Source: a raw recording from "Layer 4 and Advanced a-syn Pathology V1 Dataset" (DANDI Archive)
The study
Alpha-synuclein preformed fibrils, which seed Lewy-like aggregates, were injected into mouse primary visual cortex (V1), and neuronal calcium was imaged there in vivo, in layer 4 at 3-6 months and in another line at an advanced stage.

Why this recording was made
It is one of many runs collected to follow activity over time, not chosen for what it shows. It is a spontaneous run in a live Scnn1a-Cre:GCaMP8s mouse, 5 months after injection; the file does not say whether fibrils or control were given. Two-photon imaging of GCaMP8s, mainly in layer 4 excitatory neurons; it brightens when they fire and does not label aggregates. Left: fluorescence, fixed contrast. Right: dF/F over each pixel's 30th percentile in this clip, 0% (black) to +112% (white); fine speckle is noise, embossed edges are tissue motion. Raw frames 638-1237 of 3000, recorded at 10 Hz, 4 averaged per frame: 150 frames, 0 to 59.6 s, so fast events are blurred. Frames were rigidly aligned and smoothed; bleaching was not corrected. Scale not recorded; the picture may be rotated or mirrored.

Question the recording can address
Which cells change in brightness without a programmed visual stimulus, when, and how are those changes distributed over the field and in time?

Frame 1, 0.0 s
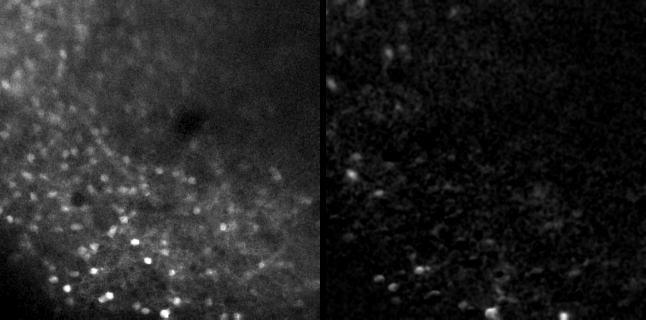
Excitatory neurons of mouse primary visual cortex, mainly layer 4 cells that receive thalamic input and pass it to the upper layers, express GCaMP8s here through Scnn1a-Cre. When such a neuron spikes, calcium enters through voltage-gated channels, binds the sensor and brightens the soma; extrusion and buffering then restore baseline. With no programmed stimulus, activity should come from recurrent and thalamic drive, shaped by arousal, plus whatever the animal happens to see. Alpha-synuclein fibrils could alter this firing through synaptic or cellular damage, but aggregates are not labelled and this animal's treatment is unstated, so one run cannot show a pathological effect.

At this moment the network is sparsely active. Most of the many labelled somata sit near their own baseline, while a scattered minority, mostly within the densely labelled territory, carry raised calcium in dF/F. Some of the brightest resting somata show little dF/F, so their brightness probably reflects sensor level or high resting calcium rather than a current burst. The unlabelled round gaps are probably blood vessels in cross-section. The sparsely labelled side of the field is almost silent, but with few resolvable somata there, probably because the plane leaves the labelled layer or light is lost, that is not evidence of quiet neurons.

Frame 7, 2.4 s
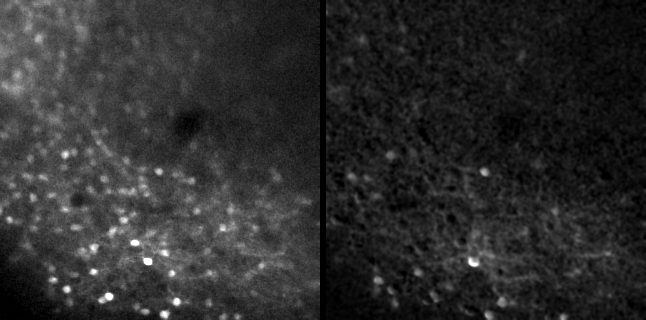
The neurons are taking turns rather than firing together. A soma at the edge of the densely labelled territory, at baseline at 0.4 s, brightens sharply by 0.8 s, then drops to about half its peak by 2.0 s and holds there. That fast rise fits a burst of spikes, while the lingering signal suggests sparser firing continues as calcium is cleared. As it declines, a second soma, near the upper border, rises at about 2.0 s, while several cells active at the start have dimmed. Such staggering suggests sparse, cell-specific drive, though it does not show that one cell excites the next.

At 2.4 s one of the brightest resting somata rises too, so its high baseline does not prevent a further increase. Thin processes beside it brighten with it, perhaps from dendritic calcium. The wider glow is weaker evidence, because nearly unlabelled tissue brightens by a similar proportion. The soma's crescent outline and the dark rims around other cells suggest tissue movement, so this change is less secure than the first.

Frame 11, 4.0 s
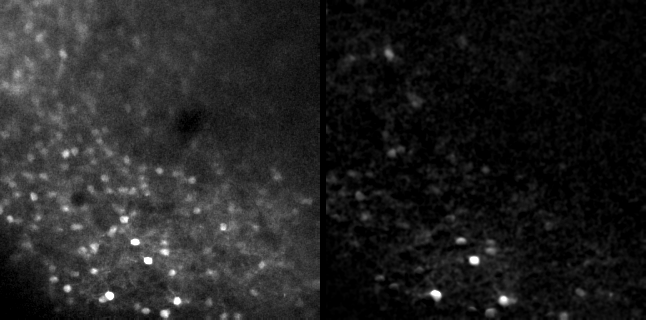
The bright soma that began rising at 2.4 s is now clearly in a sustained calcium event, so the earlier doubt about movement eases. It fills in fully by 2.8 s and stays near or above the display ceiling through 4.0 s, suggesting continued or repeated spiking, though clipping hides any early decline. At 2.8 s fine processes converging on it are strongest too, about 27% above their surroundings. They are probably its proximal dendrites, where back-propagating spikes can open calcium channels. They fade to near nothing by 4.0 s while the soma remains bright. Thin dendrites can clear calcium faster, but a small focal shift could also remove them.

Activity recruits other cells with different timing: a close neighbour rises by 3.2–3.6 s, one distant deep soma builds from about 2.0 s to a peak at 3.2 s, and another, already weakly raised, jumps at 4.0 s. A soma in the hazier labelled area also brightens from 3.6 s. This overlap could reflect shared input or local excitation. The general dimming at 4.0 s reaches nearly unlabelled tissue, so it says little about network activity.

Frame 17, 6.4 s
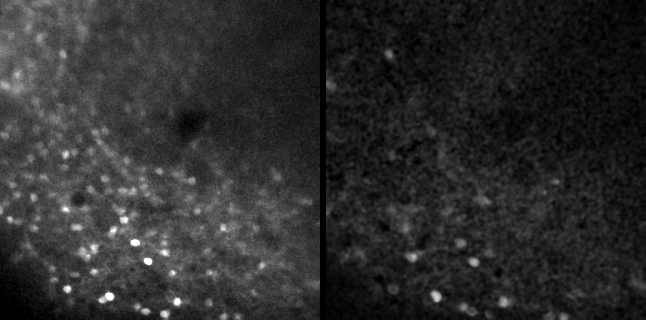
The strongly active neurons wind down at different rates. The sustained bright soma stays near the ceiling through 4.8 s, then dims steadily but is still well raised at 6.4 s, consistent with spiking that slows while calcium is cleared and the sensor unbinds. The deep cell that jumped at 4.0 s instead holds a plateau from 4.4 to 5.6 s and has lost only about a quarter by 6.4 s, so its firing outlasts that of the first. Their close neighbour keeps a moderate signal until about 6.0 s. These different time courses suggest that each cell's own firing matters, even if they share some input.

A soma on the sparsely labelled side rises faintly at 4.4 s, peaks near 4.8 s and fades by 5.6 s, so that side does contain active neurons.

At 6.4 s a soma left of the fading pair jumps. It is compact and its rise far exceeds its surroundings, so a fresh burst is likely. The broad brightening at the same moment reaches nearly unlabelled tissue in similar proportion, so it is not evidence of neuropil recruitment.

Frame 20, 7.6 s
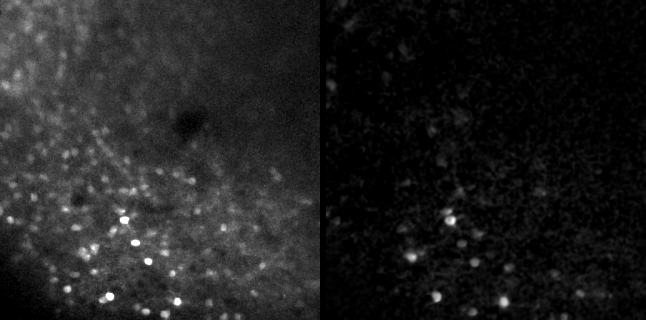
Firing shifts to a new neuron while the earlier burst keeps decaying. A soma just above the fading pair is barely raised at 6.8 s, jumps by 7.2 s and is brighter still at 7.6 s, consistent with renewed spiking. A smaller signal touching it rises too; it appears at 6.8 s, but movement distorts that frame, so which came first is unclear. It could be a second cell sharing input, or a process of the same neuron. The fading pair dims further, as expected if calcium clearance now outweighs any new spiking.

The soma left of the pair stays bright throughout, as expected for real firing. Two other deep neurons, which had been declining since 4.4–5.2 s, strengthen again by 7.6 s, so they probably fire a second bout.

The general glow falls sharply after 6.8 s, but nearly unlabelled tissue dims in the same proportion, so this is mainly a field-wide change in detected light or focus rather than falling synaptic input. What the system shows is sparse activity confined to individual cells.

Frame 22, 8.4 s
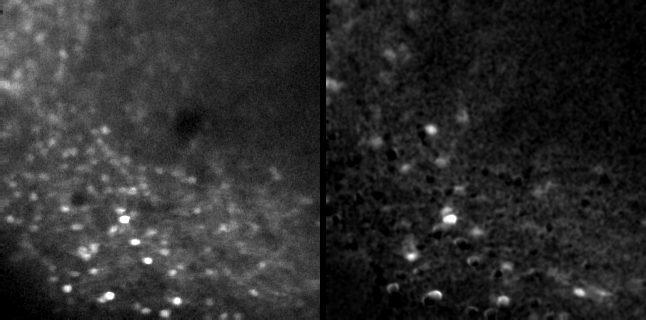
A new neuron joins at the right of the densely labelled territory: its soma, faintly raised at 7.6 s, brightens clearly by 8.0 s and stays bright at 8.4 s, with a diffuse streak extending from it that may be a calcium-filled dendrite or local neuropil. Because this rise precedes the strongest motion edges, it probably reflects spiking. The soma above the fading pair remains near the display ceiling, so its event is sustained.

At 8.4 s neuropil brightens broadly again, and several somata toward the sparsely labelled border rise together, the clearest having been only weakly raised at 8.0 s. Shared thalamic or arousal-related input could recruit them, but dark spots and crescent-shaped somata show tissue displacement at the same moment. The border soma is compact and brighter in raw fluorescence too, making real activity plausible, yet a shift bringing it into focus would look similar. Whether it outlasts the movement should help separate these.

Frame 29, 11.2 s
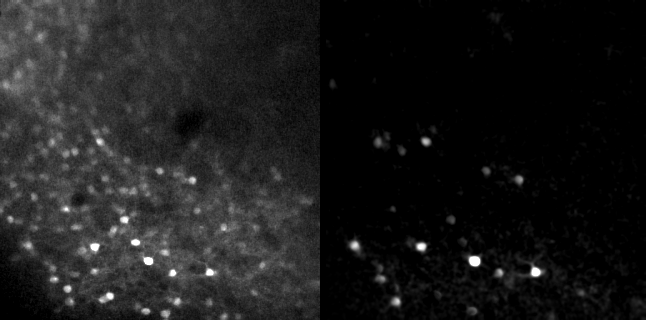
Activity peaks in many cells at once, then passes to a new, loosely synchronous group. At 8.8 s around ten scattered somata are strongly raised together, including the border cells from 8.4 s, but most fade within a second. Shared drive is plausible, though displaced outlines make the exact number insecure. The soma above the old pair fades after 8.4 s and is weak by 11.2 s, while the neuron at the right of the labelled territory dips at 9.6 s, partly rebounds at 10.0–10.4 s and is low by 11.2 s.

One of the bright resting somata begins to rise around 8.8–9.2 s and reaches the display ceiling by 10.0 s. Three others, including one near the dark tissue edge, follow at 10.0–10.4 s. The first therefore starts earlier, although 0.4 s sampling cannot order the rest. Shared thalamic or recurrent drive could recruit such scattered cells.

Processes radiating from the brightest soma light up at 10.0–10.4 s, probably its dendrites. By 11.2 s motion edges have largely gone and the whole field is dimmer, yet all four somata remain compact and bright, supporting sustained calcium responses. Two weaker cells near the sparsely labelled border also persist.

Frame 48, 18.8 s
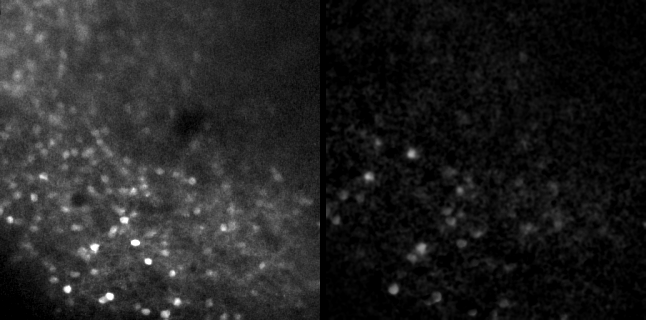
The loosely synchronous group shuts down, and its members then go separate ways. The four bright somata are still strong at 12.4 s and weaker by 13.6 s. Three are near baseline by 15.2 s, while the brightest still holds about 60% dF/F and fades more slowly, as expected if each neuron stops spiking on its own schedule. Only one fires again: the bright resting soma left of the group's centre returns to the display ceiling by 16.8 s, then decays through 18.8 s. Any shared drive therefore did not bind these cells lastingly.

Other neurons take over. One near the dark tissue edge jumps at 13.2 s, plateaus from 14.0 to 15.2 s with fine processes visible beside it, and is still raised at 18.8 s, suggesting continued spiking. From 14.0 to 15.2 s somata and surrounding neuropil brighten together at the right of the labelled territory, then fade by about 16.8 s. This glow is local rather than field-wide, so a local burst of input is plausible. At 18.0 s two somata in the upper left part of the labelled territory jump and remain bright.

The faint haze late in the interval also covers nearly unlabelled tissue, so it is probably a field-wide change in light or focus.

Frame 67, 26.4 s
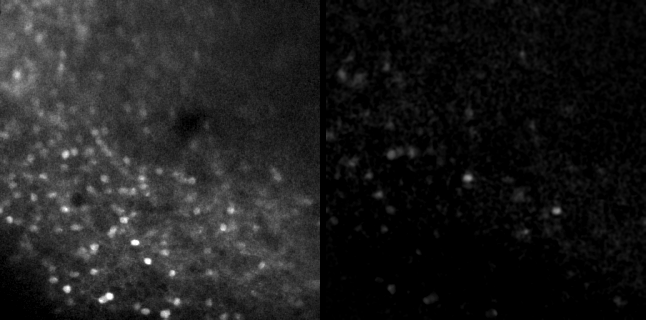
Activity passes to another set of neurons, and one fires persistently. A soma at the upper border of the labelled territory, faintly raised at 20.0 s, brightens by 21.2 s and stays strong through 26.4 s, suggesting repeated spiking rather than one brief burst. The deep bright resting soma from 16.8 s and its weaker neighbour fade mostly between 20.4 and 22.4 s.

Along the same border, the cell that jumped at 18.0 s peaks again at 20.4 s and halves by 21.2 s. As it declines, a nearby soma strengthens at 21.2 s and a third beside it by 22.0 s, peaking near 23.2 s. Because their peaks are staggered, separate bouts in neighbouring cells fit better than one common event, although shared input remains possible. Farther left, one soma nearly falls silent by 21.2 s and rises again at 24.0 s, consistent with separate bursts.

The general brightness falls between 22.4 and 26.4 s, but nearly unlabelled tissue falls with it, so weaker synaptic drive need not be involved. Meanwhile a compact soma at the right rises by 26.0–26.4 s, so individual firing continues as the number of strongly active cells shrinks.

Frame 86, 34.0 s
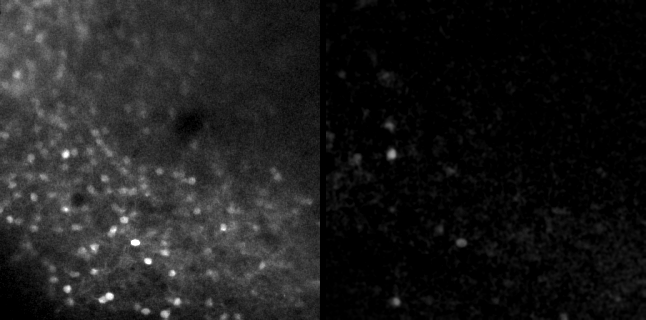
The persistently firing border neuron finally shuts off, but in steps. It peaks at 27.6 s, sinks by 28.8 s, fires again to its full height at 29.2 s and only then declines, reaching background after 32 s. Fresh bouts of spiking therefore kept its calcium raised, and clearance won once they stopped. The compact soma at the right had faded by 27.6 s, so its response was brief.

Another neuron, at the upper left border and among the cells active at 21–25 s, fires in separate bouts: it peaks near 28.0 s, stays faintly raised from about 30 to 33 s, then brightens sharply at 33.6–34.0 s in raw fluorescence too. A bright resting soma deeper in the territory rises more gradually, clearly raised at 32.8–33.2 s and still at 34.0 s. These late compact signals look cell-specific rather than part of a field-wide burst.

For most of this interval the population is quiet, with two or fewer somata strongly raised at a time, and the tissue is unusually still. The swings in general brightness at 30.4–32.8 s reach nearly unlabelled tissue, so they do not show changing neuropil drive.

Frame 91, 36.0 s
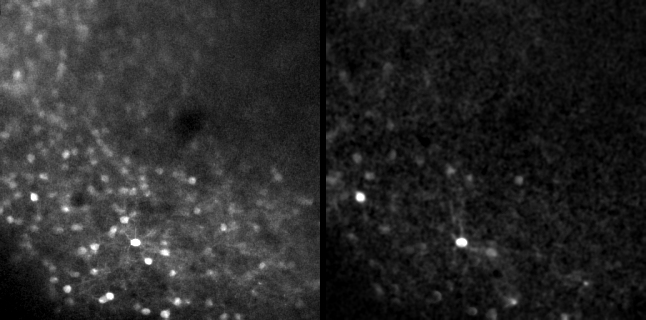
Two neurons escalate from weak to strong firing together as earlier cells wind down. A soma at the left of the labelled territory is only faintly raised at 34.8–35.2 s, then jumps to the display ceiling at 35.6 s and stays there, as expected from a sudden burst. The bright resting soma deeper in the territory holds a moderate signal through 35.2 s, strengthens sharply at the same moment and reaches the ceiling at 36.0 s, probably because it fires faster. Their shared onset could reflect common input, but one coincidence does not establish it.

As the deeper soma peaks, thin processes extend from it, clearest as two strands on one side. They are probably dendrites filled with calcium by back-propagating spikes. A weaker neighbouring soma and a cell near the field's lower edge rise too, which could reflect shared input or local excitation.

The upper left border neuron bright at 34.0 s declines stepwise to a weak signal, so its latest bout was brief. The broad haze from 35.6 s reaches nearly unlabelled tissue, so it is not recruitment, but it cannot explain two such large, compact responses.

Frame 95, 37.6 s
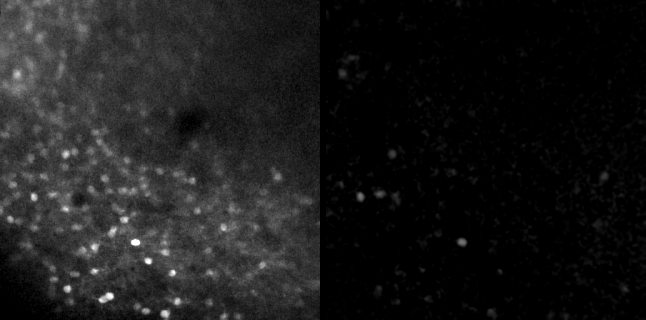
The two strongly active neurons now wind down in parallel, probably because their bursts have ended and firing tapers off. Both somata remain near the display ceiling at 36.4 s, then dim stepwise to roughly 40% dF/F by 37.6 s, halving in about 1.2 s. The related sensor jGCaMP8s halves in about 0.2 s in fly visual neurons [PMC10060165], so residual spiking or slow calcium clearance probably stretches this decay. The similar time course need not mean shared input.

The deeper neuron's presumed dendrites are largely lost by 36.4 s while its soma is still bright, repeating the earlier sequence. Faster clearance in thin processes fits, although a slight focal change could also hide them. Its weaker neighbour fades by 36.8 s.

Beside the left-hand neuron, another soma rises weakly at 36.8 s and persists through 37.6 s, so a little firing probably continues. The background falls even over nearly unlabelled tissue by 37.6 s, so a field-wide change in light or focus probably contributes and the darkness cannot be read as network silence; the two somata were already dimming before its deepest fall.

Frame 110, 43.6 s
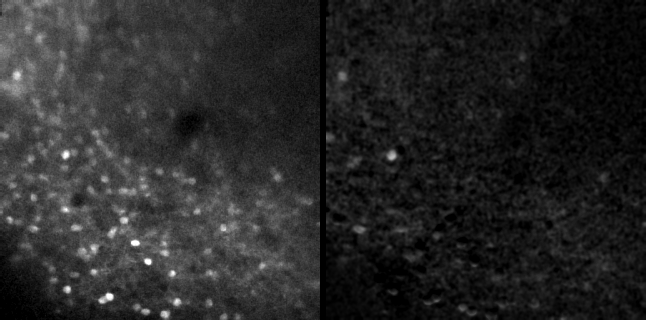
The network passes through its quietest phase, then one neuron near the upper left border of the labelled territory, the same one that flared at 34.0 s, builds a new calcium event. That soma is faintly raised at 37.6 s, lost by 38.8–40.0 s, raised again from 41.2 s, peaks at 42.0 s, dips slightly and climbs higher at 43.6 s. Because it was active before the motion edges at 43.6 s, renewed, probably repeated spiking is likely, although the dark spot beside it means displacement may exaggerate its latest brightness. Its return after some seven seconds suggests a recurrent preference of this cell rather than a one-off burst.

The two neurons from the earlier strong bursts finish decaying, with only traces left by 39.6 s, so calcium clearance is not opposed by substantial new firing. A soma at the field's left edge rises at 40.4 s, peaks near 41.6 s and is fading by 42.4 s, a briefer response that does not track the border neuron.

Near-blackness at 39.6 s and the broad haze at 43.6 s both extend over nearly unlabelled tissue, so they do not by themselves establish silence or recruitment. The paired bright and dark edges among deeper somata at 43.6 s likewise favour movement over synchronous firing.

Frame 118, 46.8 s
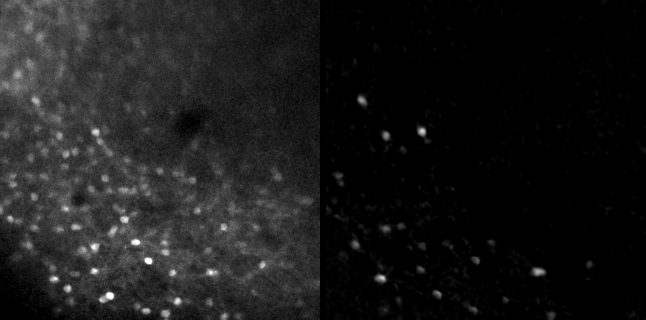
Activity passes along the border of the labelled territory and then spreads deeper. The border neuron from 43.6 s brightens once more at 44.0 s and stays compact, supporting real spiking, then decays almost to baseline by 45.6 s. A cell deeper on the left flares at 44.0–44.4 s and fades similarly, a brief burst.

Replacements start at different times. Another border soma, with a smaller signal touching it, is bright by 44.8 s and remains so, as does a soma at the right. A soma in the hazier area is faint at 44.8 s, jumps at 45.2 s and is dimming by 46.8 s; a third border cell and one near the dark tissue edge follow at about 45.6 s. The first of these border somata and the hazier-area soma lie well apart yet rise within about 0.4 s, which suggests shared input rather than contact between neighbours.

From 44.0 to 46.0 s the deeper neuropil is about 10% brighter, unlike the unlabelled side, and ends abruptly by 46.8 s. Local synaptic input could raise it, but crescent outlines at the same time make a focal shift possible. Several weaker deep somata appear together by 46.4 s; many persist at 46.8 s at about half strength or more, so some recruitment is plausible.

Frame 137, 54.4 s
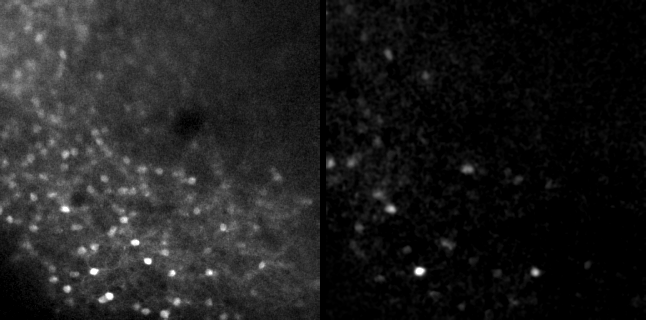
Activity passes from the border and left-hand cells to two strongly firing deep neurons. The border soma and the hazier-area soma dim at 48.0 s and brighten together at 49.2 s, joined by the small signal touching the first. Shared input could drive this second joint bout, but motion edges at 48.0 s mean a focal shift may have deepened the dip. Both then decay, as does a deep left soma that fired strongly through 49.2 s.

At 51.6 s one deep soma and another at the right, a member of the group active at 10–13 s, both jump to near the ceiling. The deep one had already fired briefly at 50.0 s. The right-hand cell dims by 54.4 s while the other stays bright, so their firing diverges after a loosely shared onset. Thin, curving processes near the persistent soma are visible at 51.6 s, strongest at 53.6 s and faint by 54.4 s. They come and go under a constantly bright soma, so clearance alone does not explain them.

By 53.6–54.0 s a soma farther left and another near the border newly brighten. At 50.4–50.8 s labelled tissue dims about 10% more than the unlabelled side, with active somata low too; a brief lull before the 51.6 s rebound is plausible, though focus could contribute.

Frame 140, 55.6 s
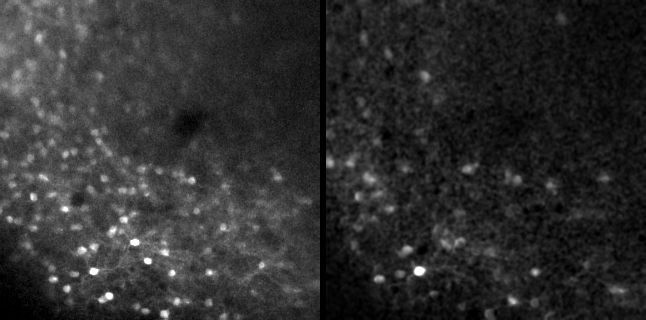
The deep neuron keeps its calcium high while weaker neighbours join it. Its soma stays clipped through 55.6 s, consistent with continued or repeated spiking. A thin process reaching from it toward the right brightens at 54.8 s and remains only faintly visible afterwards. Its return could reflect renewed back-propagating spikes or a small focal shift, so the fading noted at 54.4 s need not mean faster dendritic clearance alone.

Two somata to its left, faint at 54.4 s, rise by 54.8 s and persist, before the strongest haze. Local excitation or shared input is plausible. Meanwhile the right-hand cell decays, as does the soma farther left that had just brightened, marking a brief response. The border soma stays moderately active, and a soma in the hazier area strengthens by 55.2 s as its neighbour dims.

At 55.6 s more signals appear, but haze over nearly unlabelled tissue and dark spots beside crescent-shaped somata suggest displacement; this is weak evidence for broad recruitment.

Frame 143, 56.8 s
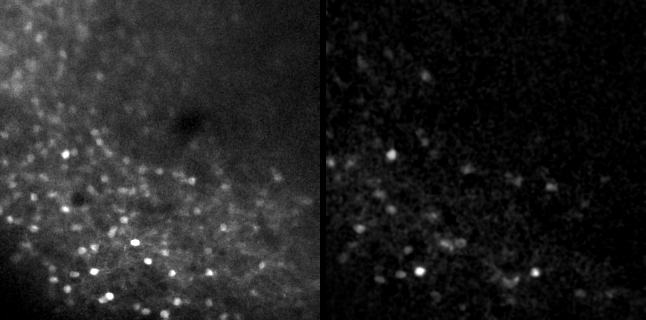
A fresh burst starts in one neuron while the right-hand deep neuron rebounds and much of the other activity fades. In the upper left part of the labelled territory, the soma that flared at 34.0 and 44.0 s is near baseline at 56.0 s, only faintly raised at 56.4 s, then jumps sharply by 56.8 s in raw fluorescence too. It is compact and rises as the haze falls, so abrupt spiking is far likelier than a focal shift, and its repeated bouts mark it as one of the recurrently active cells here. The right-hand deep soma, which had declined to about half its peak at 55.2–55.6 s, strengthens at 56.0–56.4 s and stays bright, suggesting renewed firing.

The persistent deep neuron remains very bright, but its left neighbours weaken by 56.8 s, so their activity does not simply follow its calcium. A diffuse, curved signal beside the right-hand deep soma appears at 56.4 s and persists, perhaps from dendrites or local neuropil.

Many signals that appeared at 55.6 s, including those in the hazier area and along the border, dim with the background, which supports a displacement or field-wide contribution rather than lasting broad recruitment.

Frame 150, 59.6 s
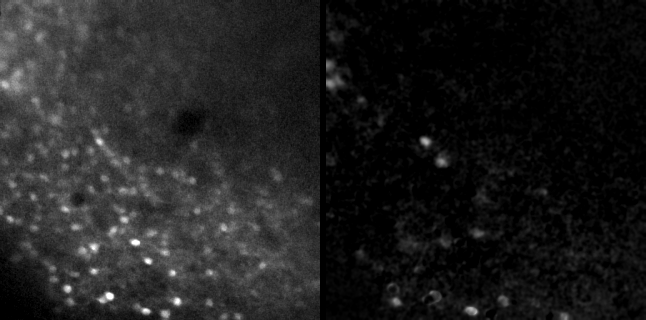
Activity moves from the deep neurons to two neighbouring cells at the upper border of the labelled territory. One border soma, faint at 56.8 s, strengthens through 57.6 s and nears the display ceiling by 58.4 s. A second beside it is bright by then and peaks at 58.8 s. Both remain compact at 59.6 s, supporting real spiking. Their staggered onset fits local excitation or shared input reaching them at different strengths, but does not show that one drives the other.

The upper-left neuron's burst is brief, fading from 57.2 s. The persistent deep neuron and the right-hand deep soma stay bright through 57.6 s, then dim stepwise and are lost by 59.6 s, probably as firing stops and calcium clears, although displacement may hasten the loss.

A cluster in the hazier area brightens from 58.4 s and outlasts the haze, so some recruitment there is plausible. Ring-shaped deep somata mark movement, making the new deep signals at 59.6 s less secure.

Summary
Excitatory neurons of mouse V1, mainly in layer 4, probably combine thalamic and recurrent input. When they spike, calcium entry brightens GCaMP8s, and clearance plus sensor unbinding then dim it. Over this minute, activity stayed sparse and passed among changing sets of cells. One soma held a strong event from 2.8 to 4.8 s, and another, close by, took over at 7.2–8.4 s. The busiest moment was 8.8 s, with around ten strongly raised somata. Four scattered somata were active together by 10.4 s; most had shut down by 15.2 s, and one fired strongly again by 16.8 s. A border neuron fired in bouts from 21.2 to about 30 s. From about 25 to 43 s the population was quiet, apart from a few brief events such as two neurons that jumped together at 35.6 s and decayed by 39.6 s. A border cell and a hazier-area cell were active from 44.8 to about 50 s, deep neurons from 51.6 to 57.6 s, and two neighbouring border cells at the end. Most broad brightness changes also reached nearly unlabelled tissue, so they do not establish network-wide recruitment or silence. Exceptions were a local glow at the right (14.0–15.2 s) and a deeper one (44.0–46.0 s), the latter during movement.

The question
Partly answered. Without a programmed stimulus, a changing minority of neurons brightened, mostly in the densely labelled territory and along its border, with fewer in the hazier and sparsely labelled areas. On average about seven somata were strongly raised at 8–16 s, about one at 24–44 s and four or five afterwards. Some responses were brief (44.0, 56.8 s); others lasted seconds (2.8–4.8 and 51.6–57.6 s) or came in repeated bouts, as in one upper left border neuron at 28.0, 33.6, 44.0 and 56.8 s. Most were staggered, with loose overlap at 8.8, 10.4–12.4, 35.6–36.4 and 44.8–49.2 s. The compact somata at 7.6, 34.0 and 46.8 s are the clearest evidence. Uneven labelling biases the spatial map, motion and haze obscure broad events (8.4, 43.6, 55.6 s), and 0.4 s sampling hides fine firing order. Neither the cause of the activity nor any fibril effect can be determined. Elsewhere, fibril-seeded somatosensory cortex showed raised spontaneous activity nine months after seeding [PMC8643497], but this animal's treatment is unstated.

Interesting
1. Firing waxed and waned with tissue movement: busy at 8–16 and after 44 s, when the tissue shifted more, and sparse at 24–44 s, when it was still. Arousal or body movement could drive both. Confidence is moderate for the association here and low for the cause: motion can create false signals, and other runs gave mixed results. Layer 4 excitatory cells barely respond to running in darkness but do during visual stimulation [PMC5030095], so lighting matters. Simultaneous running, pupil and face recordings would test this.

2. Distance did not predict joint firing. Neighbouring border cells were sometimes active close together, yet near pairs were no more correlated than far ones across the clip, and the best-matched border and hazier-area cells (44.8–50 s) lay well apart. This favours scattered ensembles over local clusters. Confidence is moderate, as events were few. Correlations over the full run, compared with tuning, would test it.

3. Thin processes brightened with strongly active somata and twice faded first (2.8–4.0, 36.0–36.4 s). Back-propagating spikes with faster dendritic clearance could explain this, but in a third cell they came and went under a bright soma (51.6–54.8 s). Confidence is moderate for dendrites, low for clearance. Faster volumetric imaging with a calcium-insensitive structural marker would help.

4. Bright resting somata differed: some changed little at the start, while others fired strongly (2.4, 10.4, 36.0 s). High sensor expression or high resting calcium could produce this. I am confident of the diversity, not its cause. Co-expressed red protein and lifetime calcium imaging would separate these, and aggregate staining could test any pathology link.

